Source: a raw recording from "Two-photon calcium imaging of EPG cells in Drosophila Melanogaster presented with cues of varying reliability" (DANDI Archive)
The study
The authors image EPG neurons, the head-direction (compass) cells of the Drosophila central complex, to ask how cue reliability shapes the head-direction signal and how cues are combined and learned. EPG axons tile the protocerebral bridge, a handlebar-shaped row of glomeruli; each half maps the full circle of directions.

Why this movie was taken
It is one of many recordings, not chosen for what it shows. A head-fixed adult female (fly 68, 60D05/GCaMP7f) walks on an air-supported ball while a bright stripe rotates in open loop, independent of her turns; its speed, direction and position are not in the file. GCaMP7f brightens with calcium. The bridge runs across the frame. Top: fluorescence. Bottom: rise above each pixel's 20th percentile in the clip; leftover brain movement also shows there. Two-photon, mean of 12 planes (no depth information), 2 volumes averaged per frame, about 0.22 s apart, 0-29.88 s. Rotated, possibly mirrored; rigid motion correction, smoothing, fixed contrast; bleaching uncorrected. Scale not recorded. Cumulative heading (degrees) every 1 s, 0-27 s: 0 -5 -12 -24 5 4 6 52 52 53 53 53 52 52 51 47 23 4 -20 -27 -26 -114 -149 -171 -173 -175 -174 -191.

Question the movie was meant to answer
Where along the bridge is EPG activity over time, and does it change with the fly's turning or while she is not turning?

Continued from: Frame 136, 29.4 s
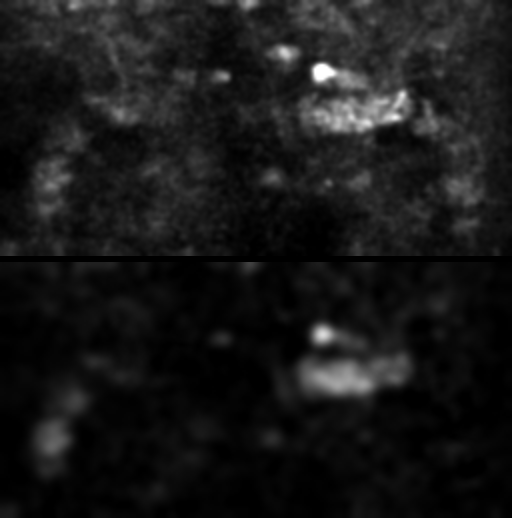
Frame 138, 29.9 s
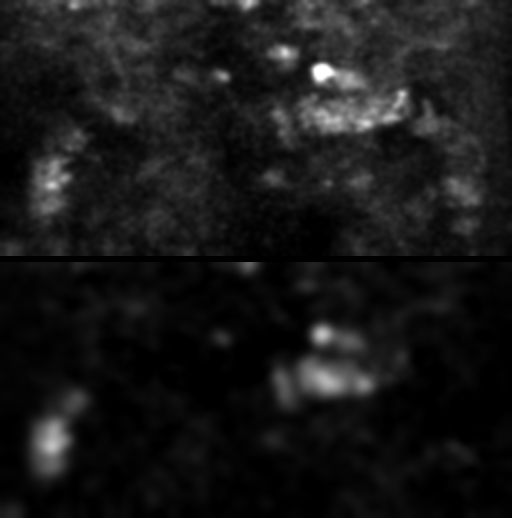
The EPG bump finishes its slide, moving by about half a glomerulus in its usual direction and tightening. In the half first called curving, calcium drains from the lateral edge of the active patch, while the narrow glomerulus near the midline, barely visible at 29.4 s, rises steadily through 29.9 s. In the other half, activity near the medial end of the arm fades and the outer-arm glomerulus brightens, so the copies agree. Recurrent excitation and broad inhibition are probably concentrating activity at the new site.

Nearly this pattern appeared at 7.9 and 19.2 s, so the compass returns here about every 11 s. The last circuit kept to that interval despite the backward step and half-map jump near 22-23 s, which is easiest to explain if a steadily rotating stripe sets the pace and the bump is recaptured by it. Without the stripe's record, or heading after 27 s, this remains an inference. The far lateral end has not clearly relit, unlike at 19.2 s.

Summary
EPG neurons hold the fly's heading estimate as one bump of activity, seen twice in the bridge. In other work, recurrent excitation and inhibition sustain the bump, PEN neurons shift it with turning, and ring neurons tie it to visual cues. Here the two copies stayed within a fraction of a glomerulus of the same wrapped position and mostly moved in one direction. The bump slid between neighbouring glomeruli from 0 to 9.4 s, stepped back slightly, and re-formed a quarter to a third of the map further on by 11.1 s. It slid again until about 20 s, crossing into a negative turn (15-19 s) without reversing. During a hard negative turn it stepped back nearly one and a half glomeruli by 22.5 s, relocated half a map by 23.1 s, then slid onward to 29.9 s. Counting that ambiguous jump as onward, it made about 2.4 circuits, averaging 31 degrees per second and returning about every 11.6 s. Otherwise it made 1.4. The fly's own turning (191 degrees by 27 s) explains neither the pace nor its regularity, so the rotating stripe probably set it. In four other open-loop recordings, one from this fly, the bump circled about every 1.9 or 3.9 s in either direction along the bridge, as expected if each trial's stripe speed sets the pace.

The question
The movie answers where the activity is clearly: paired patches circulate through the bridge, with similar positions at 1, 13 and 24.4 s and near 7.6, 18.2 and 29.9 s. It also shows clearly that activity moves while heading barely changes (7.0-7.9, 10.5-15.0 and 23.1-25.7 s). The effect of turning is answered only partly. Counting the jump as onward, position followed time with no measurable dependence on heading. Changes of speed recurred at the same stage of each circuit whether or not she turned. The large backward step came with the turn of about 120 degrees at 20-22 s, but a smaller one came at the same stage while she stood still. Calcium summed over the bridge rose by over a third during that turn and was lowest near 13-14 s, after several seconds of standing still. Without the stripe's position, and with heading sampled once a second until 27 s, visual drive and self-motion cannot be fully separated.

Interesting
1. The bump's irregularities recur at fixed places: a stall then a slide at 55-65 degrees per second (4.4-6.8, 15.5-18.1 and 27.5-29.9 s), and a backward step then a relocation with the far lateral end lighting first (9.4-11.1 and 20.7-23.1 s). The recurrence is clear; the cause is a guess. The stripe may cross a badly learned part of the visual map, or be hidden; some arenas leave a gap behind the fly (PMC5440168). Stripe records, or changed stripe speed and brightness, would test it.

2. The larger backward step at 22.5 s may mean that strong self-motion briefly adds to this stage-locked retreat. Confidence is low, from one event. Repeated turns against known stripe motion at each stripe position, with PEN neurons silenced, would test it.

3. The outer-arm copy looked weak each time activity first entered it (6.3, 17.7, 26.8 s), but its rise relative to resting fluorescence matched the other copy's. Dim labelling or sampling there is likelier than a true difference between halves, with good confidence. Plane-resolved imaging with a calcium-insensitive second fluorophore would settle it.

